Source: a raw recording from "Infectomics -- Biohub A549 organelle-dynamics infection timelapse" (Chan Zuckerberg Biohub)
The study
Live A549 human lung adenocarcinoma cells carrying a fluorescent organelle reporter and a viral-infection sensor were filmed on Mantis, a combined label-free and light-sheet microscope. The archive was made to follow organelles over time with and without flavivirus infection. For this marker there are 9 fields of Zika virus at MOI 5 (well B1) and 9 of uninfected control (well A1).

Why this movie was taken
It is one Zika field from well B1, not chosen for what it shows; fields of one well can overlap. Top panel: fluorescence, green = SEC61B (endoplasmic reticulum), magenta = mCherry infection sensor. From general knowledge, not the record, such sensors are anchored in the endoplasmic reticulum until the viral protease cuts them. Bottom panel: label-free phase of the same field, one plane. There are 55 frames, 30 min apart, from 3 h to 30 h after infection (taking the archive's 'hours post perturbation' as the first frame), at 0.186 µm per pixel. The fluorescence is a projection that may miss part of the cell depth, shown with gamma 0.7 and fixed contrast; the brightest parts can saturate. Bleaching, drift and focus were not corrected. Predicted nucleus and membrane channels are not shown.

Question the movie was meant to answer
Do the endoplasmic reticulum marker, the sensor's brightness and location, and cell shape change over time after Zika virus is added, and if so when and in which cells?

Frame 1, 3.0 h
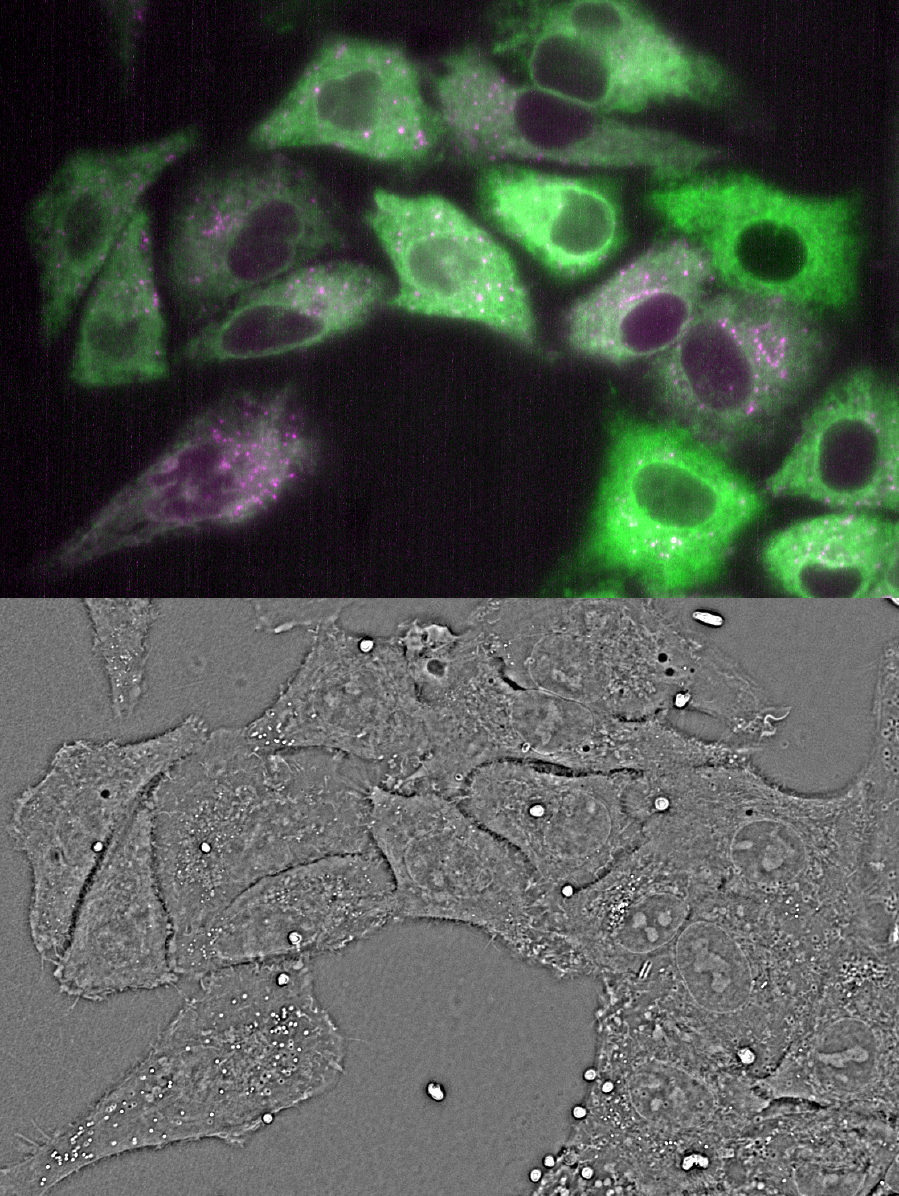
These A549 lung epithelial cells carry SEC61B, which marks the endoplasmic reticulum (ER), the membrane network that is continuous with the nuclear envelope and makes membrane and secreted proteins. Zika virus depends on this organelle. From other work, its RNA is translated at the ER into a polyprotein that the viral NS2B-NS3 protease helps cut, and ER membrane is then remodelled into replication sites, often near the nucleus (PMC6971992). The mCherry sensor should report that protease: in a related ER-anchored reporter, cutting by dengue or Zika protease frees the fluorescent part, which moves into the nucleus (PMC9640912).

At 3 h the cells show no obvious damage. They are flat and spread with intact borders, and several nuclei have clear nucleoli. SEC61B fills the cytoplasm and rims many nuclei, without a distinct compact mass, although one bright cell already has dense ER beside its nucleus. SEC61B level varies widely between cells, probably reflecting uneven reporter expression.

The sensor is partly punctate, perhaps in lysosomes or as aggregates, and it too is uneven: one bright-SEC61B cell carries almost none, so it can report little about the protease. Most nuclei already show some mCherry, easiest to see where SEC61B is weak. Uninfected cells look the same at this time, so this is leak, uncut sensor or out-of-focus signal, and infection must be judged by each cell's change from this baseline.

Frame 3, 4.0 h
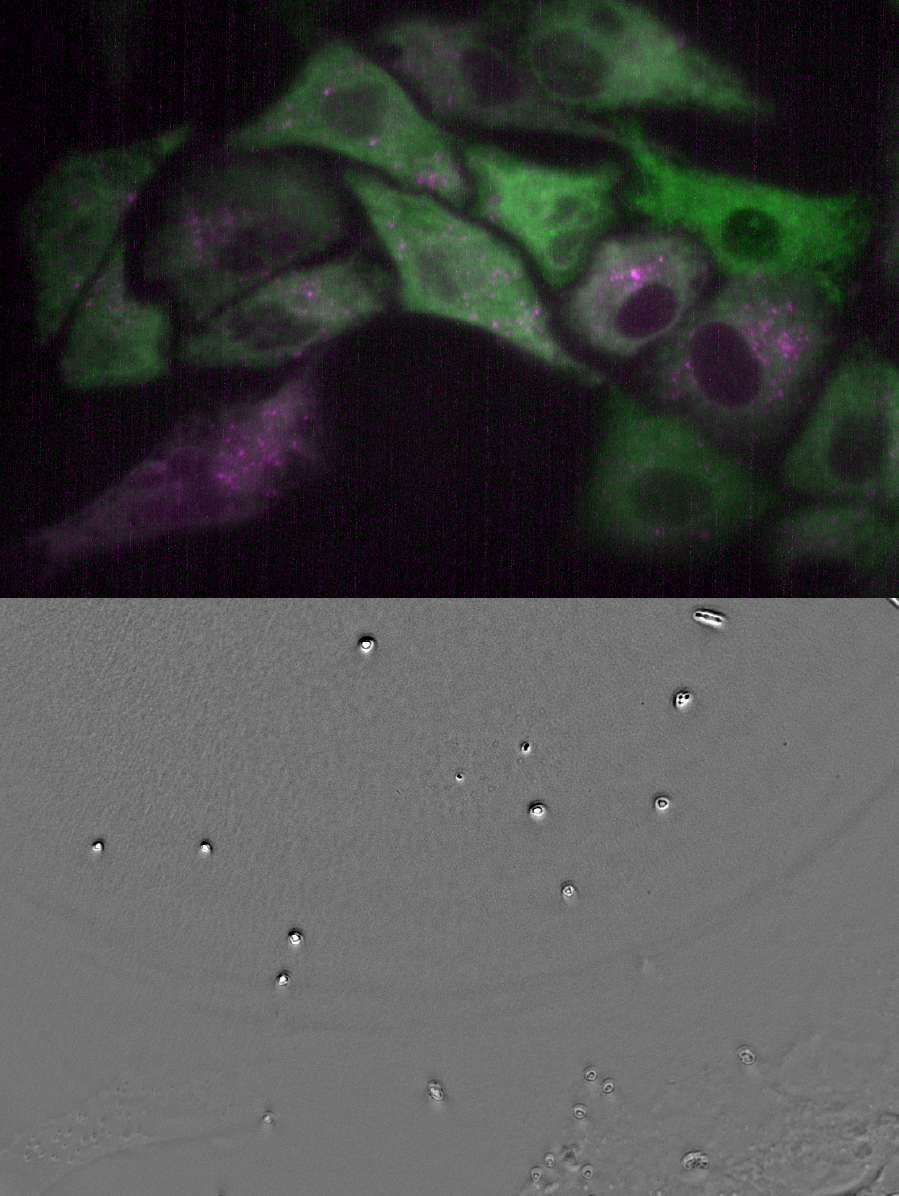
The cells are still migrating and changing shape, and nothing yet points to the viral protease acting. The central cell keeps stretching, pushing its trailing or leading tip along the cell-free gap toward its neighbours at both 3.5 and 4 h, as motile A549 cells do.

SEC61B appears to fall in nearly every cell by 4 h, but this is not ER loss: at 3.5 h it was essentially unchanged, and the simultaneous near-disappearance of cells from the phase image shows that focus moved. The odd, folded-looking nucleus in the formerly bright SEC61B cell may likewise be a different optical level through its envelope.

Sensor puncta gather beside the nucleus in one of the paired weak-SEC61B cells, already by 3.5 h, which would fit traffic of lysosomes or aggregates toward the cell centre. Nuclear mCherry does not clearly rise in any cell, so the faint nuclear signal seen at 3 h still looks like baseline.

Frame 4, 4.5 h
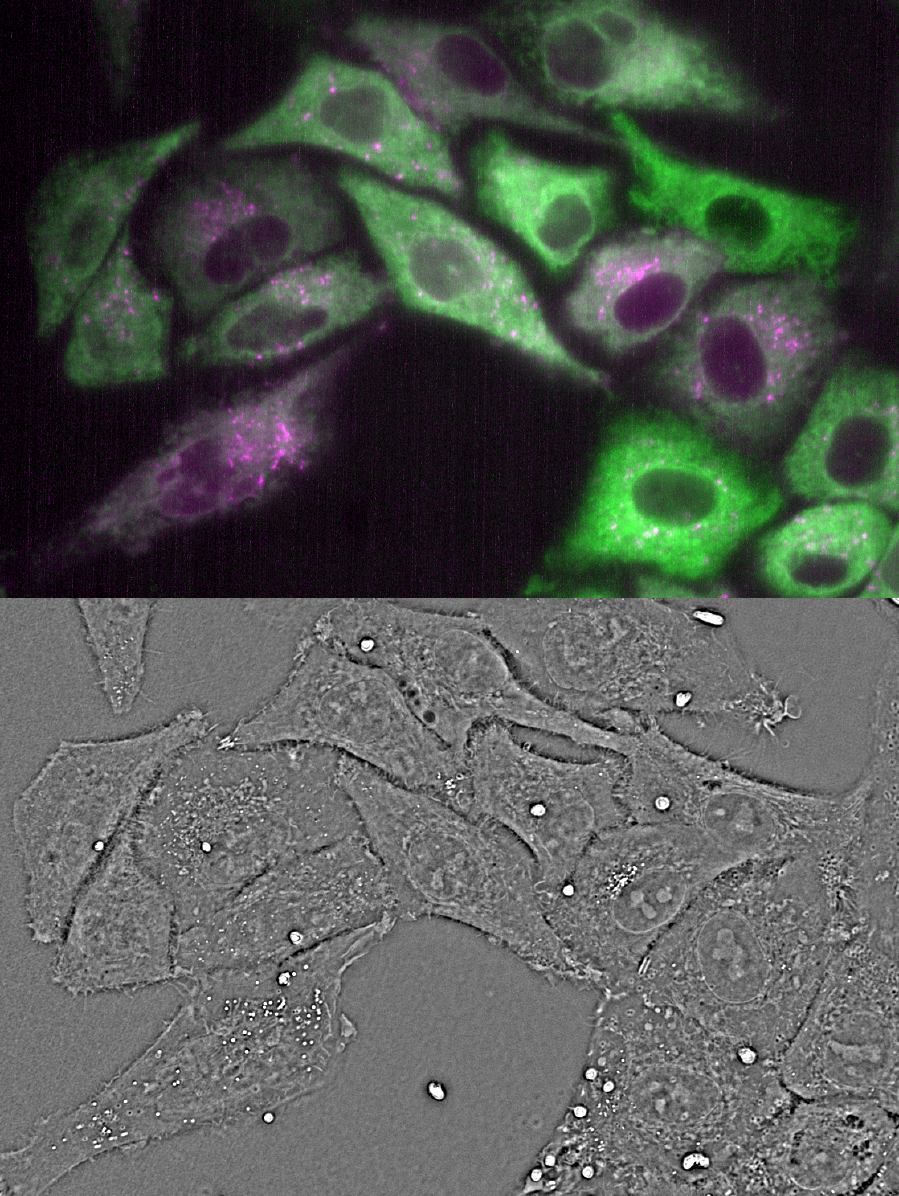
The ER is intact, and these cells still show no clear infection response. SEC61B returns across the field just as cell borders and nucleoli reappear in phase, confirming that the 4 h dip was a focus loss. The nucleus that looked folded now has a smooth oval outline with an ER rim, so its envelope was not collapsing. SEC61B remains spread through the cytoplasm, without a new compact mass beside the nucleus that would suggest viral remodelling.

In the weak-SEC61B cells, sensor puncta cluster beside the nucleus roughly where phase shows refractile granules, clearest in the smaller of the paired cells and in the elongated cell at the gap. This fits mCherry held in lysosomes or related vesicles, although some granules lack obvious puncta. Nuclear mCherry in these same cells only returns to its 3 h level after the focus loss, so there is no sign yet of protease cutting.

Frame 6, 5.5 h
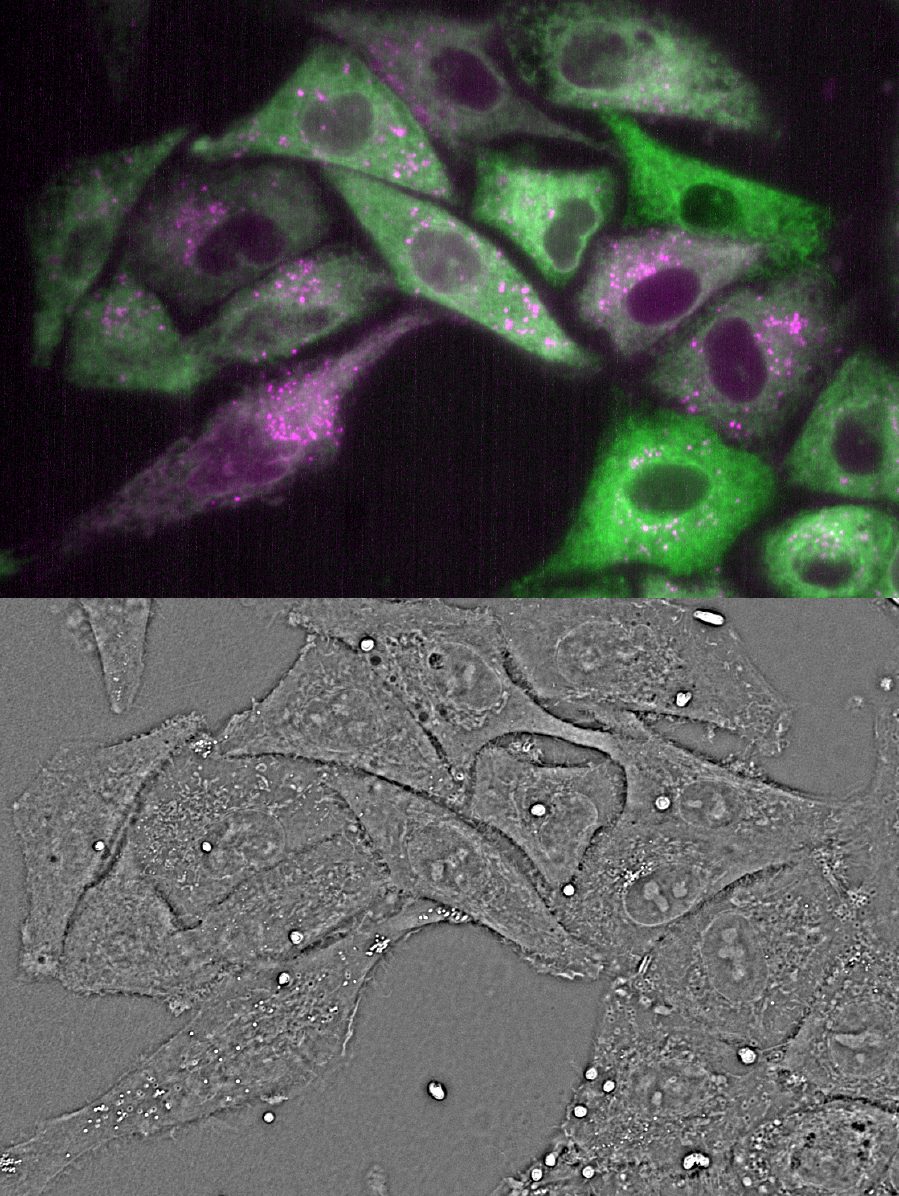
Sensor-bearing vesicles are accumulating mCherry or gathering together, while the ER still shows no viral-type remodelling. In the central cell, scattered small puncta become larger and brighter through 5 and 5.5 h and concentrate on the gap-facing side of the nucleus. In the elongated cell they pack densely beside the nucleus. Since mCherry resists lysosomal digestion, ordinary sensor turnover could produce this; focus may add some brightness. Fewer refractile granules accompany the elongated cell's cluster than at 4.5 h, weakening the match between granules and puncta, although phase samples only one plane. Nuclear mCherry does not clearly rise, so protease cutting remains unproven.

The elongated cell extends a thin process along the gap to the central cell, while its gap-facing side narrows into a concave edge, consistent with migration under tension. In the compact bright-SEC61B cell, the ER-rimmed nucleus becomes deeply indented over both frames. With phase in focus, this looks like real deformation, perhaps from mechanical load.

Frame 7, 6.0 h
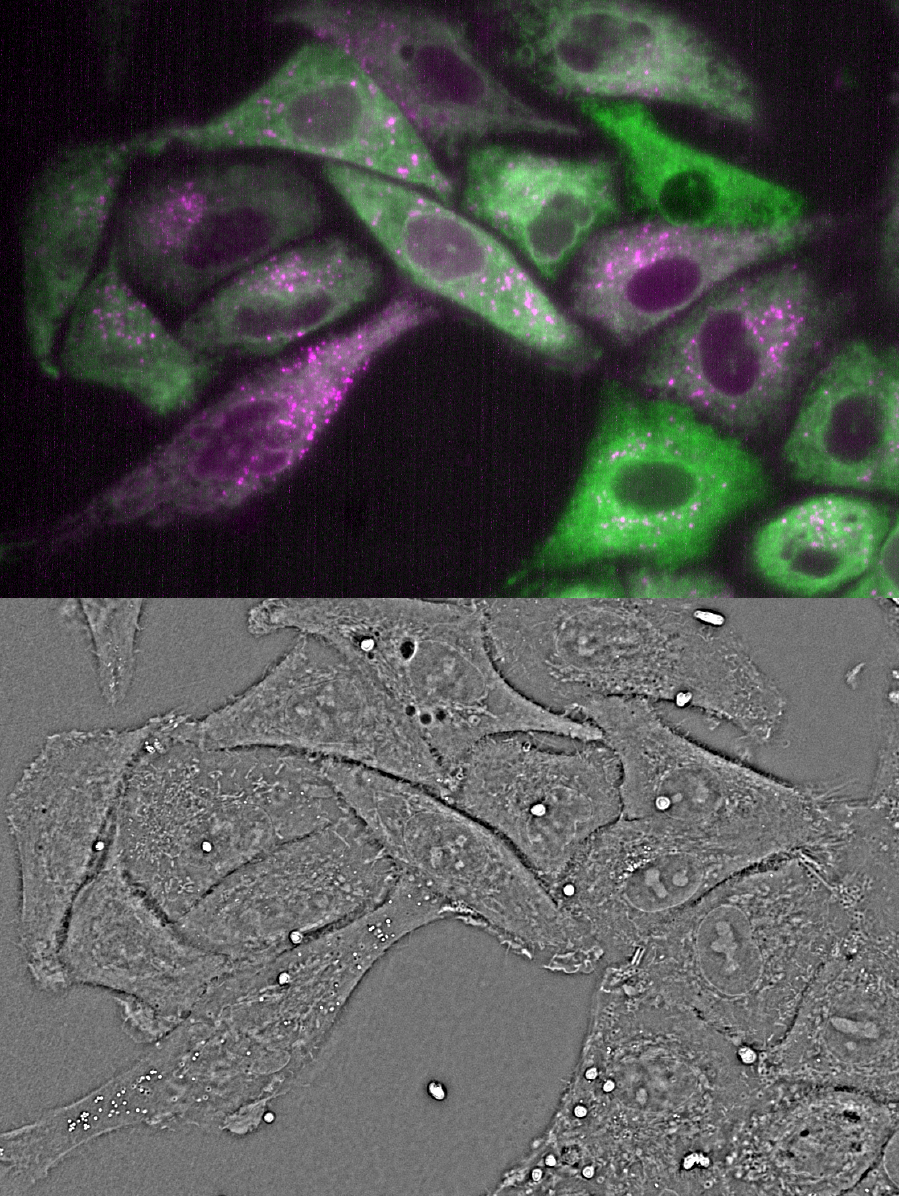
Sensor-bearing vesicles are redistributing rather than steadily collecting beside the nucleus. In the elongated cell, the dense cluster of 5.5 h spreads into a band along the nucleus and gap-facing side. In the lower of the paired weak-SEC61B cells, a tight group also loosens. This fits lysosome-like vesicles moving on microtubules, so the earlier gathering was at least partly reversible. The elongated cell's refractile granules are densest in its far tail, where few puncta lie, with others near the tip of its process, so many are probably a separate population, perhaps lipid droplets, contrary to my 4.5 h suggestion.

The compact cell's nucleus now looks lobed, with SEC61B-marked membrane running into its clefts. Its deformation therefore persists, though nothing ties it to infection. The weak-SEC61B cell at the upper edge has discrete phase-dark vacuoles, one matching a hole in its fluorescence; similar vacuoles were present at 5.5 h, so they are not a new response.

Nuclear mCherry does not clearly rise and no compact ER mass forms, leaving protease activity and viral remodelling undetected.

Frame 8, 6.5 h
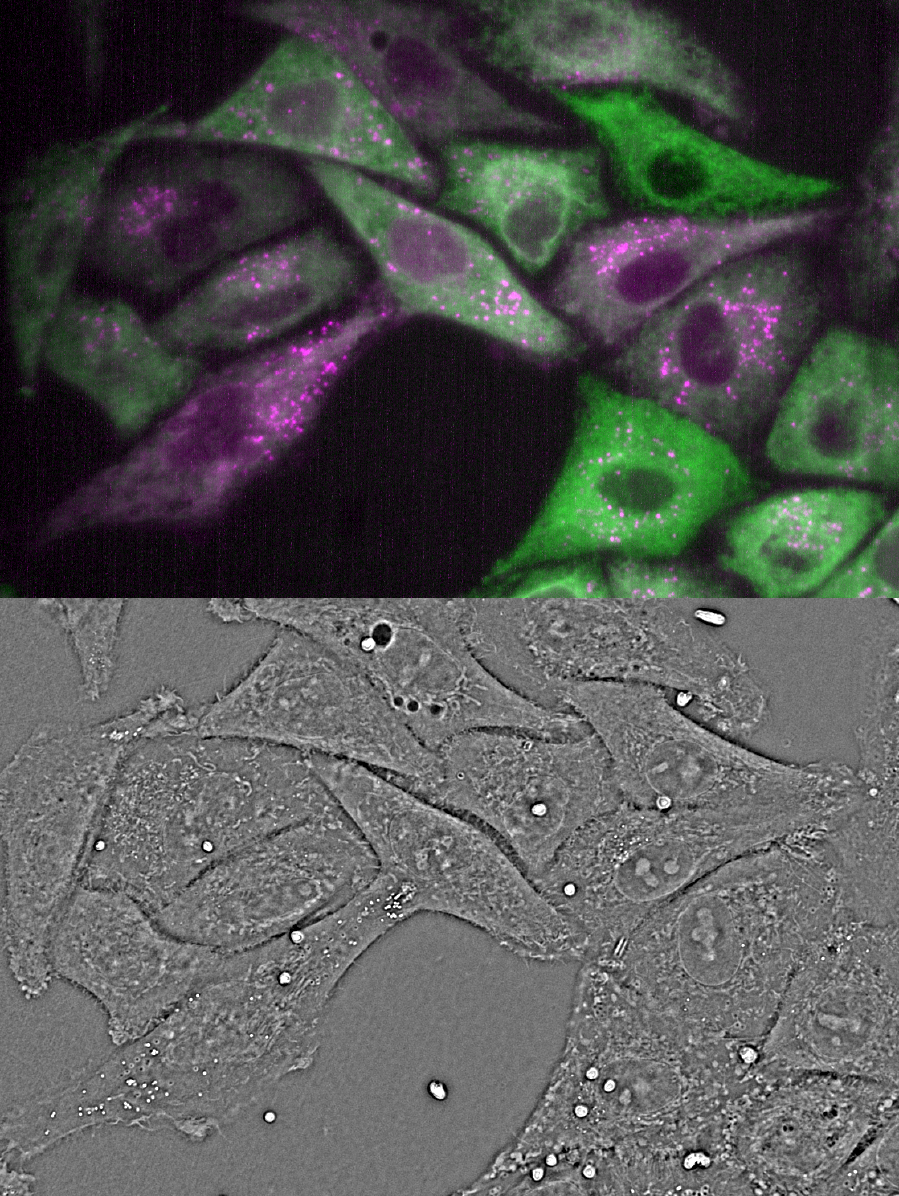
The compact cell's nucleus is recovering a smoother outline. Its clefts have largely gone, leaving an oval tapered at one end and bounded by a SEC61B rim, with reticular ER beside it. The deformation therefore looks mostly reversible, as expected if shifting mechanical load caused it, although some nuclear rims elsewhere are softer and a change in optical level may contribute. Its ER is slightly denser on one side of the nucleus, but not enough to call viral remodelling.

In the upper-edge cell, the largest vacuole is clearly wider in phase, and its hole in the fluorescence is larger too. Fusion or fluid uptake by an endosome-like compartment would explain this; it remains confined to one cell, so I would not attribute it to Zika.

In the lower of the paired weak-SEC61B cells, sensor puncta are brighter and spread around the nucleus. In the central cell they gather into a loose ring of vesicles. Nuclear mCherry does not clearly rise, so protease cutting is still undetected.

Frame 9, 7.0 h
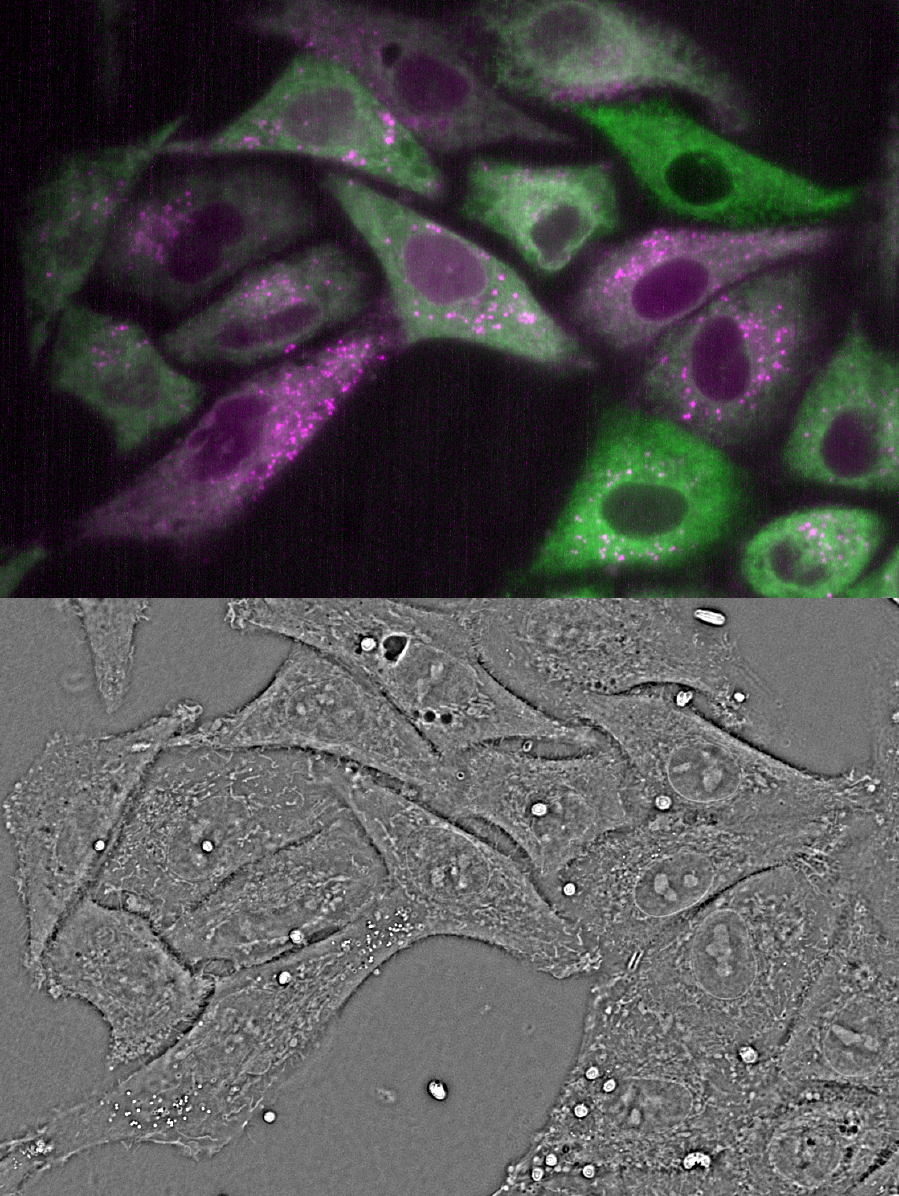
The compact cell's nucleus is notched again. Its SEC61B-lined envelope pinches off a small lobe at the end nearest the cell border, so the recovery I described at 6.5 h was premature: either the deformation fluctuates or that frame sampled a smoother level of the nucleus. Its ER is otherwise still reticular and spread through the cytoplasm.

In the paired weak-SEC61B cells, nuclei stand out more clearly, but their mCherry is unchanged from earlier hours. What falls is SEC61B signal over and around the nucleus, and it falls across the field, while thin cell margins fade and nuclei without visible sensor sharpen too. Uninfected fields also lose SEC61B signal between 5 and 7 h, so an imaging shift explains the contrast, and nothing here points to protease cutting.

Sensor vesicles keep rearranging: the central cell's loose ring gives way to a small tight cluster with scattered neighbours, consistent with continued vesicle traffic. The upper-edge cell's largest vacuole becomes irregular and its fluorescence hole smaller, so its enlargement was not sustained. No cell shows clear viral ER remodelling.

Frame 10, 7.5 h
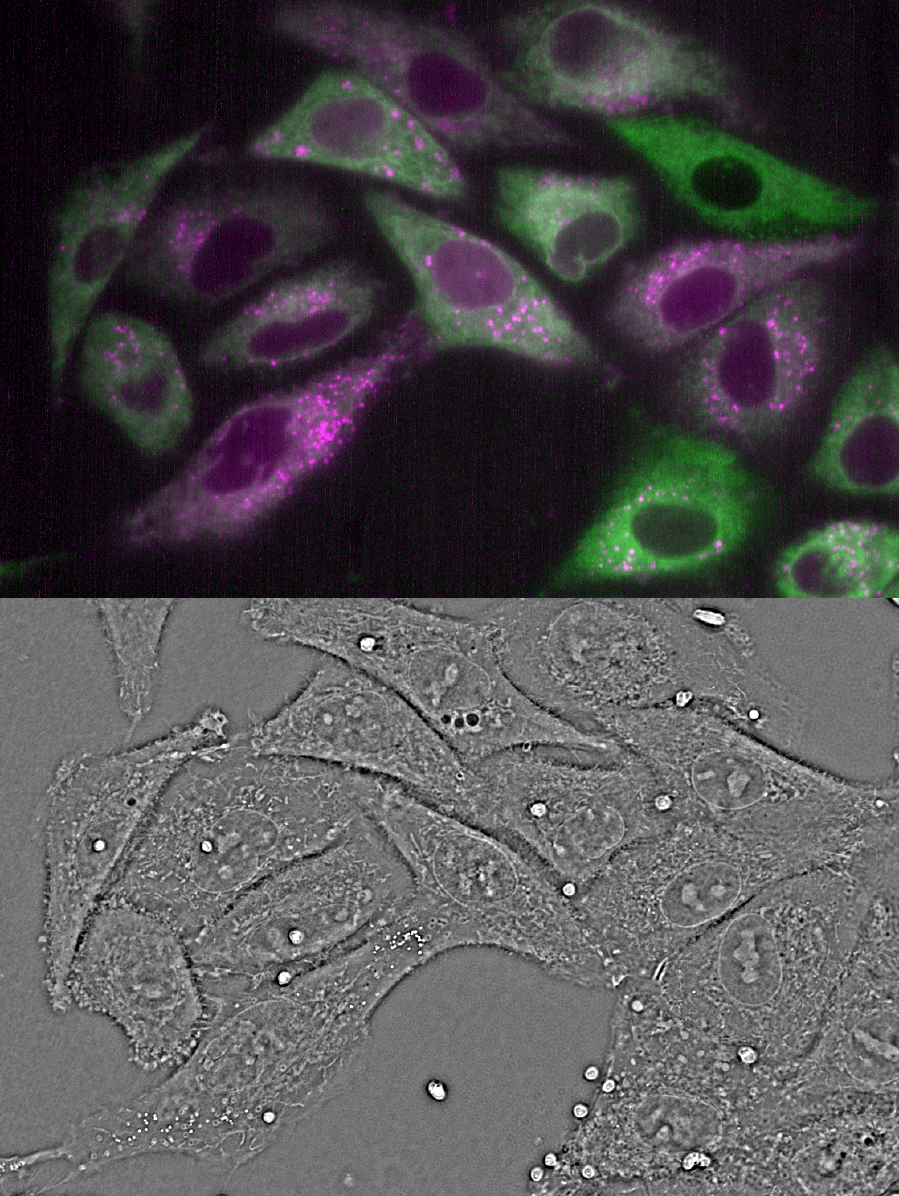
The clearest change is in the lower of the two cells at the outer left margin: it has pulled in its pointed edges and become a compact oval. Phase shows it granular with a ruffled border, so it has probably thickened as its adhesions released. This could be ordinary motility, early mitotic rounding or stress. Its nucleus is still visible and its neighbours remain spread, so I would not call this cytopathic.

The upper-edge cell has lost its largest vacuole in both phase and fluorescence, which fits collapse or emptying, while its small vacuoles persist. In the compact bright-SEC61B cell, the ER-rimmed nuclear lobe is now larger and curls around a deep notch, so the deformation is sustained across two frames, cause unknown. The elongated cell's sensor vesicles regroup densely beside its nucleus, another reversal of their earlier spreading.

Nuclear mCherry remains near its 7 h level in the paired cells and the central cell, so that candidate gains no support. No compact ER mass has formed.

